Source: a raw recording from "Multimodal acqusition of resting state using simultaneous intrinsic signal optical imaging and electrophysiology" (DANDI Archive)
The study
Sensorimotor cortex of two anesthetized squirrel monkeys was recorded at rest, over 35 sessions, with intrinsic signal optical imaging and a 32-channel linear electrode array at the same time, so that spontaneous blood-related fluctuations can be compared with local neural activity.

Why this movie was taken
It is one session of that collection, not chosen for what it shows. Adult male monkey CS (15 years), no stimulus, array inserted at a motor/premotor site. Left: still reference photo of the surface vessels, repeated in every frame. Right: reflectance change at 630 nm, without dye; mid-gray is no change, darker usually means more deoxygenated hemoglobin, brighter less. This is a slow, indirect sign of neural activity and does not resolve single cells. Harsh black-and-white speckle is likely glare, the electrode or noise. Contrast is fixed at -0.024% to +0.024%. The data were already processed by the authors, apparently filtered to slow fluctuations, then smoothed by 0.7 px; no motion correction was added. The clip is an excerpt (raw frames 970-1289 of 1840, imaged at 2 Hz, two averaged per frame): 160 frames, 1 s apart, 0-159 s. Scale is not recorded; the view may be rotated or mirrored. The electrode trace is not shown.

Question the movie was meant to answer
Does the reflectance of the cortical surface change spontaneously at rest, and if so where and over what time?

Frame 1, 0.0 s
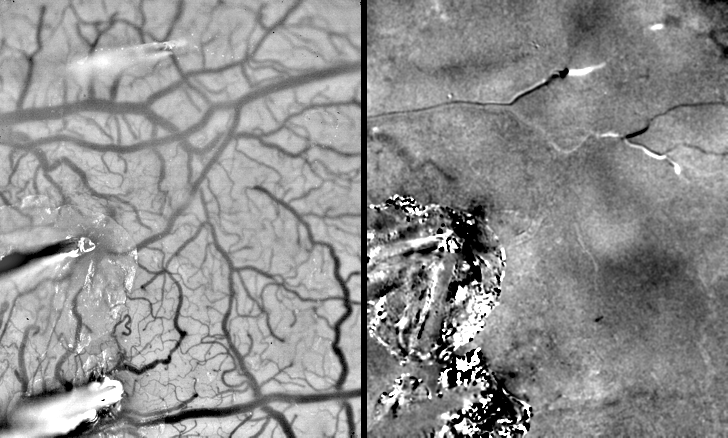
The system is the sensorimotor cortex of an anesthetized squirrel monkey, where neurons and glia depend on a dense vascular bed. Surface arteries send branches down into the tissue, capillaries unload oxygen, and veins return the blood to the surface. In the reference photo, the darkest winding vessels are probably veins, since deoxyhemoglobin absorbs 630 nm light strongly, and the wider, paler trunks may be arteries. In other work, active neurons raise oxygen use, and neurovascular signals then relax arteriolar smooth muscle, so inflow can wash out deoxyhemoglobin within seconds. Arterioles also oscillate on their own (vasomotion), near 0.1 Hz. With no stimulus, the recording asks whether such changes arise spontaneously, and where.

The cortex is already uneven at this moment. A diffuse patch of parenchyma between the central branching vessel and the dark winding vein is darker, suggesting more deoxyhemoglobin or blood volume, while the tissue beside it is slightly brighter. Most other cortex lies near its baseline. Some upper surface vessels carry sharp, paired dark and bright segments, which could reflect caliber change, shifting blood streams or slight movement. The harsh speckle around the array cannot be read as physiology. One frame cannot show whether the patch is transient.

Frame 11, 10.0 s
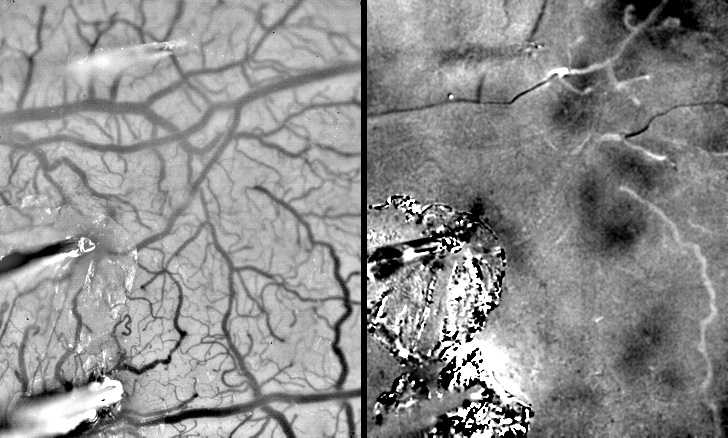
The cortex is producing a spontaneous, local blood-oxygen fluctuation with no stimulus to drive it, so the patch seen at the start was transient. The parenchyma between the central branching vessel and the winding vein darkens further until about 3-5 s, then breaks into weaker remnants by 10 s. From about 7 s, separate dark foci strengthen nearer the vein's upper end, and more tissue darkens around the upper vessels. This looks like successive activation of neighbouring territories, though a travelling wave is not established.

The winding vein faintly brightens near 3 s, clearly by 5 s, and stays bright, and an upper branching vessel follows by 7-10 s. The vein is therefore probably draining better-oxygenated blood, as expected if arteriolar inflow outpaces oxygen use. The dark tissue may reflect raised oxygen consumption or blood volume; neural bursts or vasomotion could start either. The bright area beside the array borders speckle, so I leave it uninterpreted.

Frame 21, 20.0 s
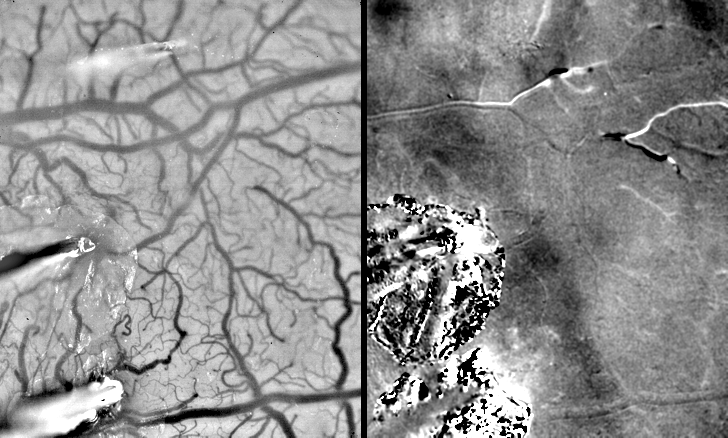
The cortex is ending one local blood-oxygen fluctuation while other territories begin theirs. The dark foci beside the winding vein weaken by 13 s and are near baseline by 15 s. The vein's brightening outlasts them, its upper course staying bright to about 20 s, so its supply of better-oxygenated blood subsides more slowly than that tissue recovers.

Meanwhile, parenchyma touching the array is darkest at 13-15 s, where glare makes it uncertain. Farther from the glare, tissue between the array and the central branching vessel darkens steadily and is darkest near 20 s, and a separate patch below the large upper trunk darkens in step with it. Shared arteriolar supply, vasomotion or linked local activity could tie the two together.

The upper vessels reverse their contrast: a downstream branch that was dark at 10 s is bright by 15 s, and the inner upper side branch and the trunk's edge follow. The downstream branch changes across its whole width, which suits caliber or blood content better than a shift; the trunk's thin edge could still be slight movement. One reversal does not establish a rhythm.

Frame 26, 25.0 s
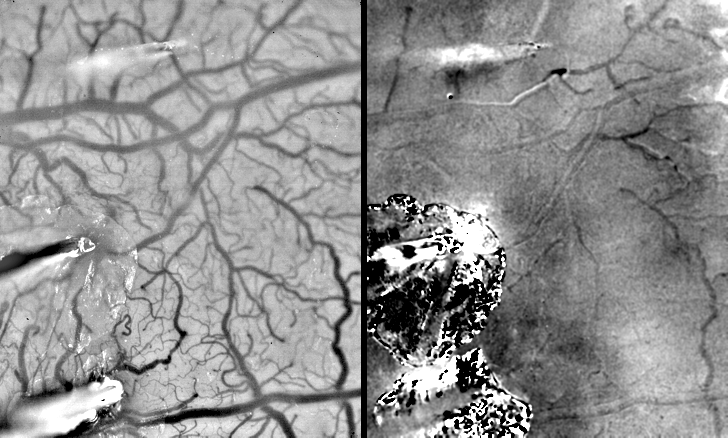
The cortex enters a widespread phase in which its veins carry more deoxygenated blood, while some of the tissue between them goes the other way. The winding vein, near baseline by 22 s, darkens across its whole width from about 23 s, and fine vessels near the upper edge also darken. In the pale upper vessel tree, which is more probably arterial, one downstream branch flips from bright to dark between 23 and 25 s. Near-synchronous change in separate vessels suggests a shared drop in flow, perhaps from blood pressure or broad arteriolar tone.

Parenchyma beside the winding vein's lower course brightens at 24-25 s, reversing the early pairing of dark tissue with a bright vein. Falling inflow would explain both: less blood in the tissue, and more oxygen extracted before it drains. This makes blood volume a likelier contributor to the earlier dark patches. The patches beside the array and below the upper trunk fade together, but a lower patch lingers. The central trunks are newly outlined by thin paired edges, so slight movement adds to their contrast, but it does not account for the vein.

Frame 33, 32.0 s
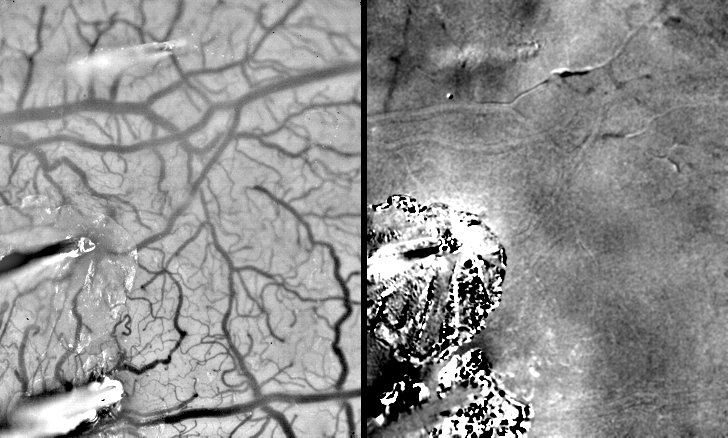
The cortex is leaving its shared venous deoxygenation, probably because inflow is recovering. The winding vein and fine upper-edge vessels stay dark through about 28 s, weaken by 30 s and are near baseline by 32 s; the upper branching vessel loses most of its dark signal over the same period. Their joint recovery supports a common flow or arteriolar-tone change lasting several seconds, though glare fades alongside it, so movement may contribute.

Parenchyma beside the vein's lower course is brightest around 26-27 s, fades by 30 s, and has become slightly darker than baseline by 32 s, with a broad, mottled dark area reaching toward the central vessel. Refilling with blood or renewed oxygen use could explain this.

Tissue below and beside the array does the opposite: it darkens around 27-28 s, then brightens with fine spots by 32 s. Local washout of deoxyhemoglobin is possible, but the spots may be glare. These opposing changes show that regional control persists alongside any shared drive.

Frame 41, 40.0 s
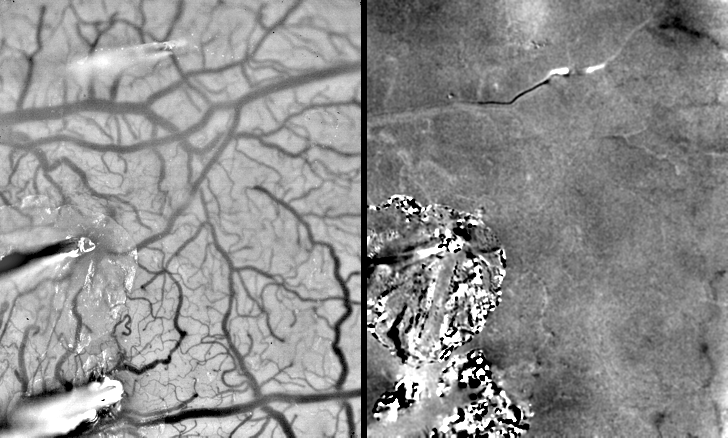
The cortex completes another local blood-oxygen fluctuation, then most of its tissue settles toward baseline together. Between the central vessel and the winding vein, the mottled dark area condenses into separate foci by 35 s, holds until about 37 s, and largely disappears by 39 s. This probably reflects extra deoxygenated blood draining away, or oxygen use falling. The vein does not clearly brighten meanwhile, so this episode lacks the better-oxygenated outflow inferred earlier; dark tissue and a bright vein are not a fixed pair.

Brighter tissue beside the array peaks around 34-35 s and fades in step with the dark foci. A shared vascular change could end both, but glare fades too, leaving the bright spots uncertain.

By 39-40 s, the lower winding vein and a short tributary darken, and fine vessels near its side of the upper edge are darker, so another reduction in flow or venous oxygen is probably beginning. Neighbouring segments of the upper side branch reverse in opposite directions, which argues against one uniform caliber change; the outer segment changes across its width, so locally opposed tone is a better guess than movement alone.

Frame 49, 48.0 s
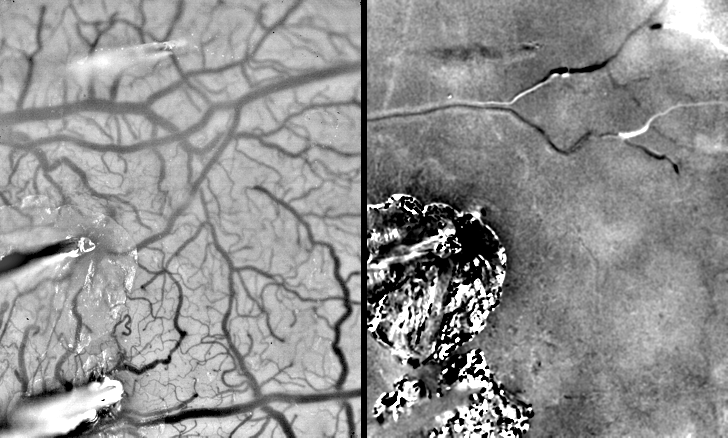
The cortex lets its drainage darken a second time while its upper vessel tree reverses. The winding vein's lower course, faintly dark at 40 s, darkens to about 43-44 s, reaching some two-thirds of the contrast it had near 27 s, then weakens and is only faintly dark by 48 s. Its upper course hardly joins in, so this fall in venous oxygen is more local than the earlier one. Parenchyma between the central vessel and the vein brightens in patches over the same seconds, so bright tissue again accompanies a dark vein, as reduced inflow would predict.

In the upper tree, the trunk and its lower branch darken together from 43 s. Two downstream branches diverge, one brightening progressively along its length and the other darkening, and the upper side branch has largely reversed by 47-48 s. The crossing trunk stays nearly unchanged, so whole-field movement is unlikely to explain this. Segmental vasomotion, with vessel wall muscle tightening in places and relaxing in others, is a better guess.

Tissue below and beside the array darkens from 41 s, peaks around 43-44 s and fades by 48 s, another brief local fluctuation. The far upper corner switches from dark to strongly bright, too abruptly at the field edge to exclude glare.

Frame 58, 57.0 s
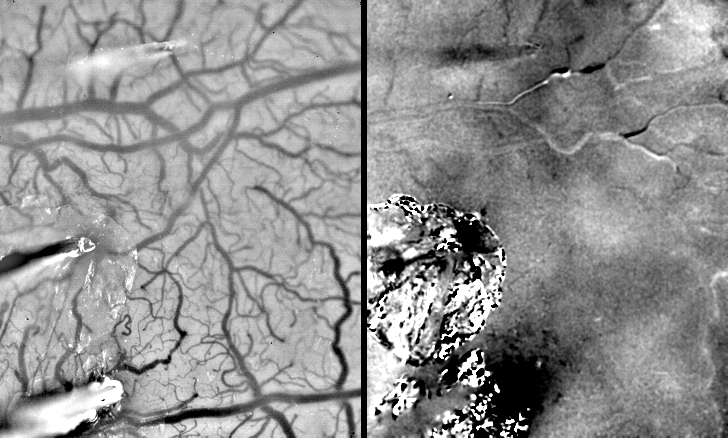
The branching upper vessel tree swings into the opposite phase, as slow vasomotion would predict. Its lower branch and one downstream branch, dark at 48 s, pass through baseline around 51-52 s and are bright by 54-56 s, while the sister branch goes from bright to dark near its origin. The upper side branch keeps its adjoining dark and bright segments, so the tree does not change as one unit. Opposed local tone is my best guess, though the authors' slow filtering can favour such swings; the brightening downstream branch is lit mainly along one margin, so a slight shift may add to it.

Tissue below the array darkens from 50 s and spreads steadily to 57 s, beyond the display range. Local deoxyhemoglobin or blood volume may be rising, but its strength and dark specks beside glare make a fluid or lighting change plausible.

Two bright parenchymal patches near the central vessel part ways: the lower one peaks around 51-52 s and gives way to darker tissue, while the upper one stays bright through 57 s, so neighbouring territories are controlled separately. The winding vein, still dark in its lower course at 49-50 s, brightens from about 52-54 s, probably draining better-oxygenated blood after that washout.

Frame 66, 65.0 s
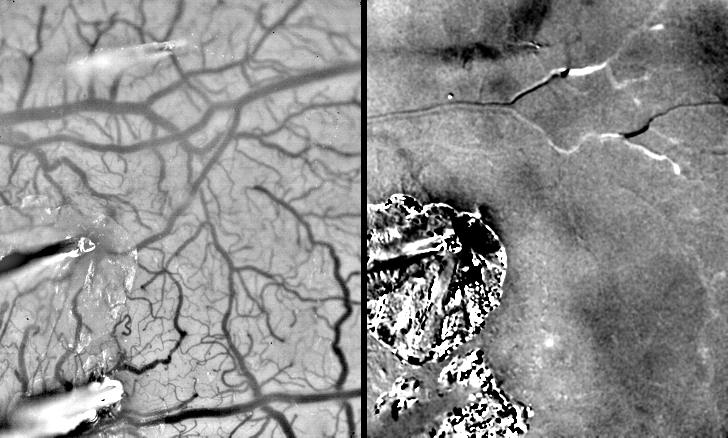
The cortex reverses its local pattern: tissue below the array recovers while neighbouring parenchyma carries more deoxyhemoglobin or blood. The deep darkening below the array holds to 59 s, breaks up by 60-61 s and gives way to brighter tissue by 64 s. Washout by inflow is possible, but the sharp bright spots there look like glare, and filtering can add a rebound. Meanwhile, tissue along the central vessel's lower course condenses into a dark focus around 60-62 s, then darkening broadens toward the winding vein by 65 s, and the bright patch nearer the upper vessels fades after 60 s. The vein dims slightly at 60-62 s but stays bright against this darkening tissue, repeating the dark-tissue, bright-vein pairing of the opening seconds, as a rise in blood volume with ample inflow could produce.

The upper side branch changes by segment: its outer part turns from dark to bright by 62 s, while its inner part and feeding trunk darken by 64-65 s. The lower branch stays bright, and its bright downstream branch strengthens. If this is vasomotion, it is slower here than the usual 0.1 Hz and not shared across the tree; vessel shifts remain possible in the downstream branch.

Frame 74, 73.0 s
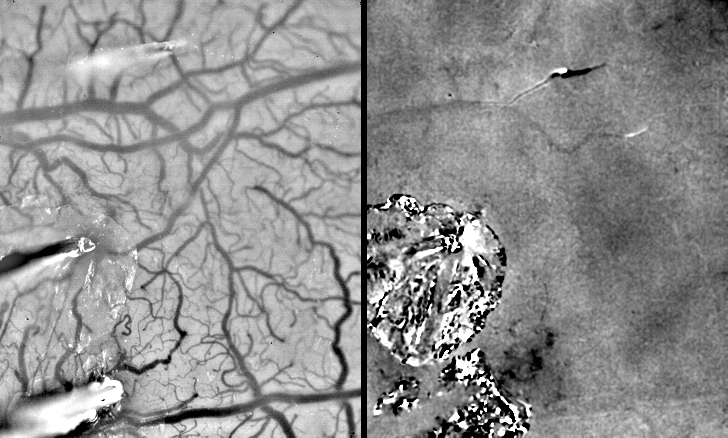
The cortex brings its vessel tree and most tissue back toward baseline while a new local rise in deoxygenated blood begins below the array. From 68 s, tissue there darkens, and by 72-73 s the darkest parts form fine, branching lines roughly where the reference photo shows a small dark venule. Deoxygenated blood is probably collecting in that local drainage, though nearby glare keeps this tentative. On the other side of the array, a rounded territory below the large upper trunk does the opposite, brightening to about 68-69 s and then fading.

The dark territory between the central vessel and winding vein is broad at 66-68 s, then splits into a focus nearer the upper vessels and an oblique band. Staggered blood-volume changes could explain this without a travelling wave. The vein stays bright beside it to about 69 s and loses that brightness by 72 s.

The upper side branch reverses segment by segment by 69 s: its inner part brightens as its outer part darkens. The lower branch loses its brightness between 66 and 70 s, before the glare changes abruptly, and its downstream branch follows at 70-72 s. That order favours vessel tone over a lighting change, though slight movement may contribute in the downstream branch.

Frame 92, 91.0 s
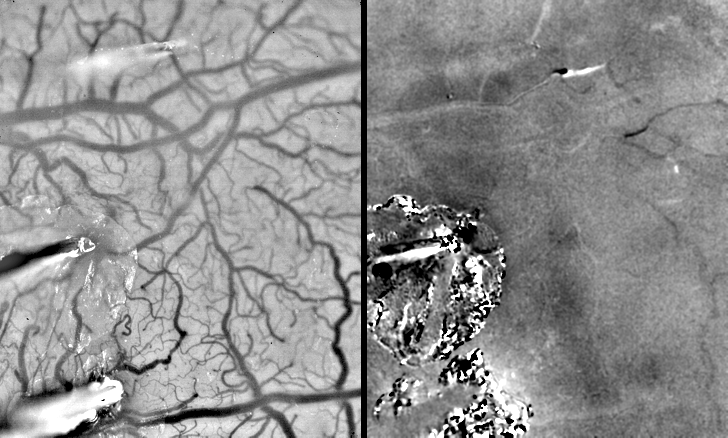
The cortex moves its local rise in deoxygenated blood from one territory to others, while its upper vessels reverse phase. The darkening below the array shrinks to a single focus by 79 s, on a bulge of the small venule, and is nearly gone by 88 s, so that venule probably clears. The older patch beside the winding vein's upper end persists to about 84 s, joined by tissue around the downstream fork, then fades. By 88 s two other territories darken together, one between the array and central vessel and one below the large upper trunk, the same pair that darkened near 20 s. By 91 s dark tissue extends along the central vessel's lower course, and the winding vein darkens faintly, consistent with deoxygenated outflow.

One downstream branch of the upper tree brightens strongly by 76 s opposite its dark sister, then turns dark between 82 and 85 s; the upper side branch swaps its bright and dark segments around then. Glare builds from 76 s and collapses only after 88 s, so it does not time these reversals. The first branch changes across its whole width, which favours segmental vasomotion, while the newly outlined central vessel shows that slight movement is present too.

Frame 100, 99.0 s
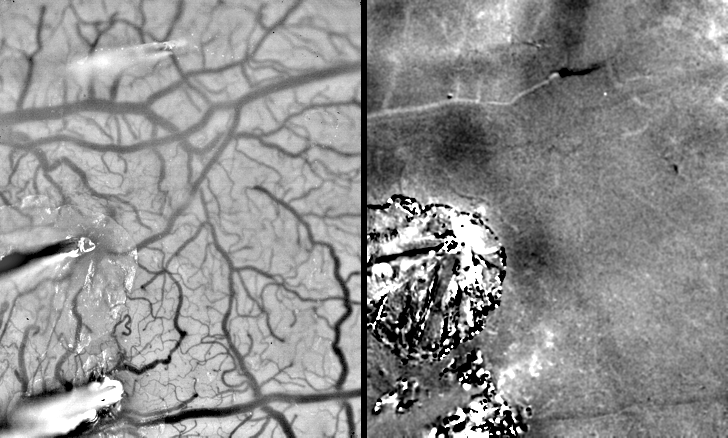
The cortex again shifts its local load of deoxygenated blood, this time toward tissue around the array. The dark territory along the central vessel's lower course breaks up by 94-95 s, and the winding vein's faint darkening also clears, consistent with that tissue's outflow recovering. Parenchyma below the array forms a brighter patch from 92 s and stays bright, probably through washout of deoxyhemoglobin, though its fine spots may be glare. Two dark foci strengthen together by 98-99 s, one below the large upper trunk and one beside the array. Both territories had darkened near 88 s and eased by 93-94 s, so this is a recurrence about ten seconds later. Raised oxygen use or blood volume could produce it, and their shared timing suggests common supply or linked activity; the glare reverses just beforehand, so the nearer focus is less certain.

The upper side branch's outer part turns from bright to dark by 94 s, while one downstream branch goes from dark to faintly bright, then weakens. The feeding trunk brightens as a thin line along its margin, suggesting caliber change or vessel shift more than altered oxygenation.

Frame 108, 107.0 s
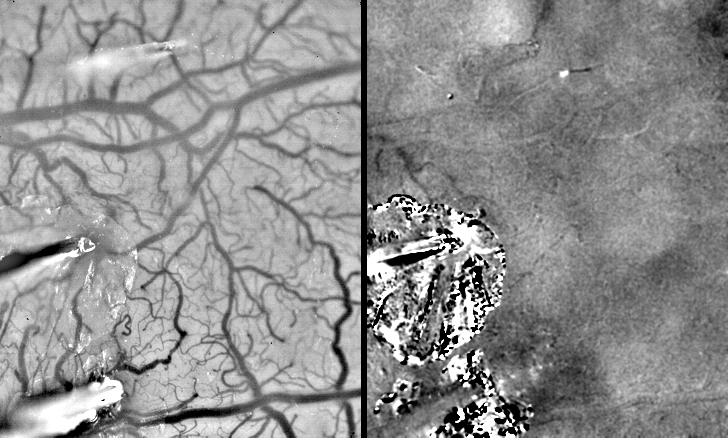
The cortex ends one pair of local deoxygenation episodes and starts another elsewhere, as its upper vessels settle. The dark focus below the large trunk and the one beside the array are deepest at 98-100 s and fade almost in step, both reaching baseline by about 105 s; tissue beside the array then overshoots to brighter than baseline by 107 s. Extra deoxygenated blood has probably drained or been washed out. Their matched rise and fall in separate places would suit local units under a shared vascular or neural influence. Tissue below the array reverses too, going from bright to dark by 106-107 s, and a fainter dark area forms between the central vessel and the winding vein. The vein itself shows no clear change.

In the upper tree, one downstream branch brightens near its origin at 100 s and along its length by 102 s, while a thin vessel beside it darkens, then both fade by 107 s. The trunk margin and side branch also lose contrast. Outward-spreading vessel tone is possible; thin paired lines elsewhere, and small vessels newly outlined above the array, show that slight movement may contribute.

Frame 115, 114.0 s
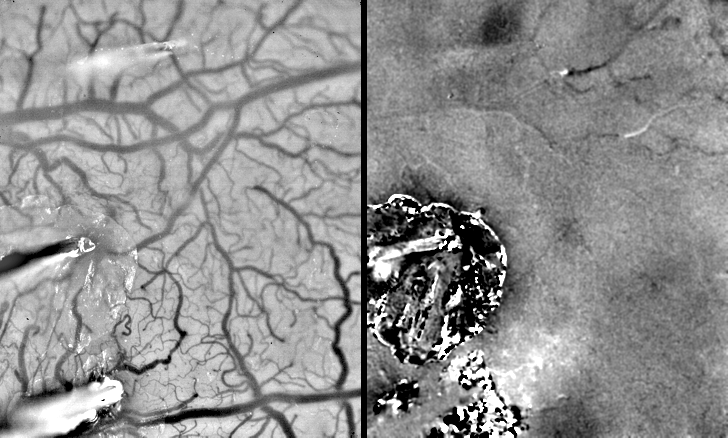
The cortex ends two local deoxygenation episodes together while its upper vessel tree becomes active again. Tissue below the array stays dark through 109 s, lightens at 110 s and is brighter than baseline by 112-114 s. The dark area between the central vessel and winding vein strengthens until about 109-110 s, then fades to a weak remnant. Inflow probably washes deoxyhemoglobin from both, yet the vein shows no clear brightening. The rim around the array darkens as the glare changes abruptly, so lighting or fluid could contribute to the brightening beside it.

The upper side branch darkens from 110 s, and the dark signal reaches its outer part by 112-114 s. One downstream branch brightens from 113 s beside its faintly darker sister, repeating the pairing seen near 102 s. That return would suit vasomotion close to 0.1 Hz, but earlier swings were slower and slight movement remains possible. Tissue near the upper edge flips from bright to dark by 113 s, though its closeness to glare limits interpretation.

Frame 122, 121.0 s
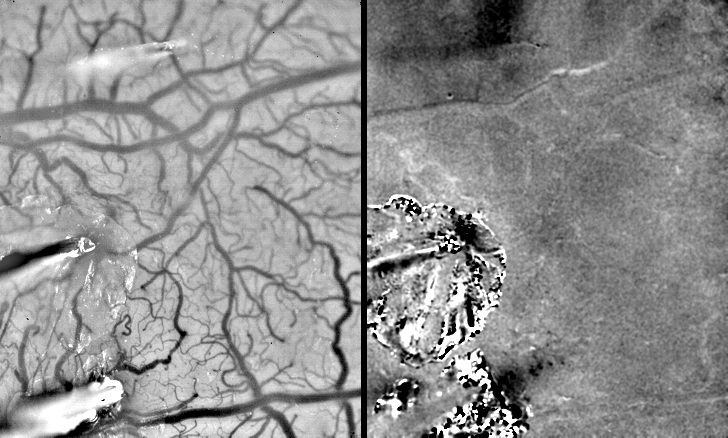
The cortex comes close to a shared baseline, with local blood-oxygen changes now mostly confined to its margins. Tissue below the array stays bright through 116 s, fades by 118-119 s, then darkens in specks near the small dark venule by 121 s. Deoxygenated blood may be collecting there again, but the specks adjoin glare and could be surface reflections. The remnant beside the central vessel and a patch near the lower edge also fade, while the winding vein becomes very faintly brighter by 121 s, possibly late, better-oxygenated outflow.

The upper side branch loses its dark signal by 118-119 s and is bright along its length by 121 s; the downstream branch fades over the same seconds. That reversal suits vasomotion, yet a thin dark line appears on the large trunk's margin just then, so slight movement may contribute. The dark patch at the upper edge deepens and spreads, but its straight border follows a reflection in the reference photo, so I would not call it oxygenation.

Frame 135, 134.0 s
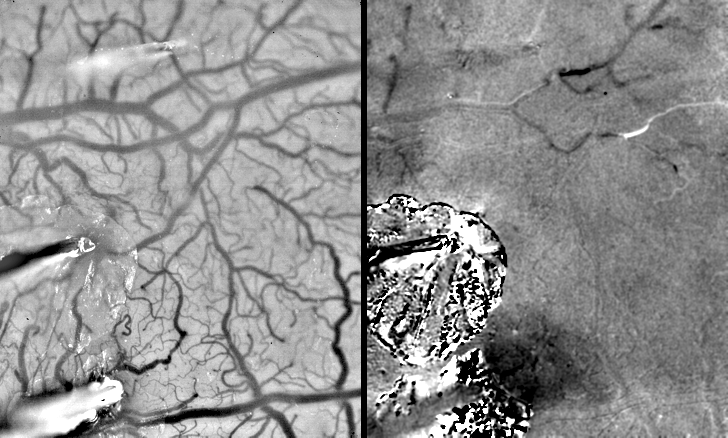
The cortex moves from near quiet into a strong vessel-tree reversal, while deoxygenated blood probably builds up below the array. The upper side branch brightens to about 125-128 s, then turns dark by 132-134 s. One downstream branch does the opposite: dark near its origin at 125-130 s, it is bright along its length by 134 s. Both change across the vessel's width, as opposed vasomotion could produce; the large trunk's thin margin, flipping from dark to bright, would equally suit a small tissue shift. Bright phases of the downstream branch near 104, 116 and 136 s are too unevenly spaced for a steady rhythm.

Parenchyma around that branch darkens strongly by 128 s and clears by 132-134 s, a brief local fluctuation. The winding vein's upper course and a fine twig beside it darken with this tissue at 127-131 s, then recover, so here tissue and drainage change in the same direction, as raised oxygen extraction or slower flow would predict. Below the array, dark specks give way to a smooth, broader dark patch from 130 s, which favours tissue blood over the surface reflections I suggested at 121 s, though glare still borders it.

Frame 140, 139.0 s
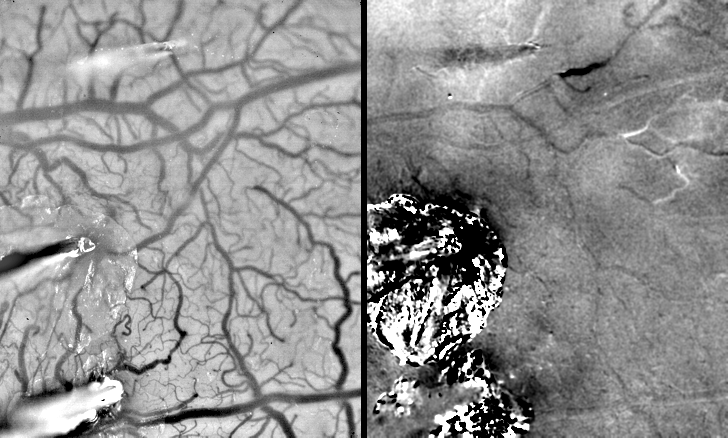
The cortex clears most of the deoxygenated blood that had probably gathered below the array, while its upper vessel tree shifts branch by branch. The patch below the array holds through 135 s, shrinks from 136 s and is a small remnant beside the glare by 138-139 s. Inflow may be washing out deoxyhemoglobin, but bright specks remain and the glare around the array reverses over the same seconds, so the case I made at 134 s for tissue blood is weaker.

In the upper tree, the bright downstream branch fades from its outer part back to a short segment at its origin, while a finer twig beyond its sister brightens. The upper side branch stays dark along its outer part and the lower branch stays dark too, although the trunk's bright margin disappears by 138-139 s. The vessels thus do not recover together, which suits local tone more than one rigid shift, though faint outlines of the large trunks show that some movement is returning. Tissue near the upper edge brightens further to 138-139 s, but the reflection there darkens too, so lighting or surface fluid could contribute. The winding vein shows no clear change.

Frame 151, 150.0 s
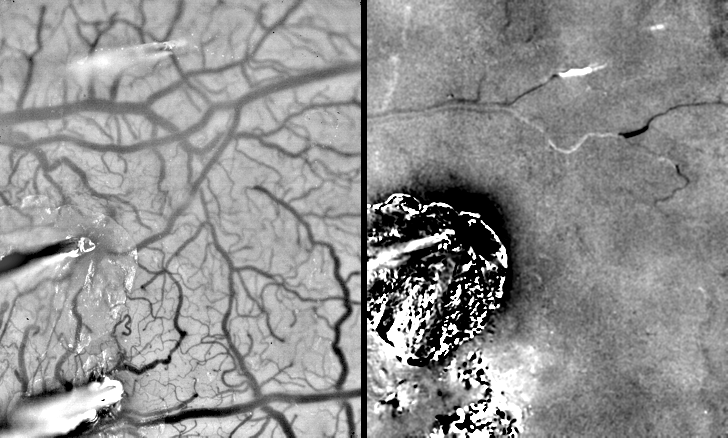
The cortex swings its largest clear territory, the parenchyma between the central vessel and the winding vein, to a bright phase while the upper vessel tree reverses again. That tissue brightens from about 142 s, is brightest at 147-148 s and is already dimming by 150 s. It lies away from the glare, so loss of deoxyhemoglobin, through washout or lower blood volume, is a reasonable reading. The winding vein does not brighten with it, which makes lower blood volume at least as likely as better inflow.

In the upper tree, one downstream branch fades by 143-144 s and is dark by 146 s, while its sister stays faintly bright and a twig beyond it darkens by 148-150 s. The upper side branch goes from dark to bright over 144-146 s. It was also bright near 121-128 s, so this swing took roughly 20-25 s, which would suit vasomotion slower than 0.1 Hz. Large trunks are briefly outlined at 141-143 s, so slight movement could contribute.

Below the array, parenchyma brightens from about 146 s and strongly by 150 s, as a darker patch just above it weakens. The small dark venule there brightens faintly at 146-148 s, as better-oxygenated outflow would, though the glare nearby is also shifting. Tissue near the upper edge loses its brightness as the reflection there fades, so that change was probably lighting.

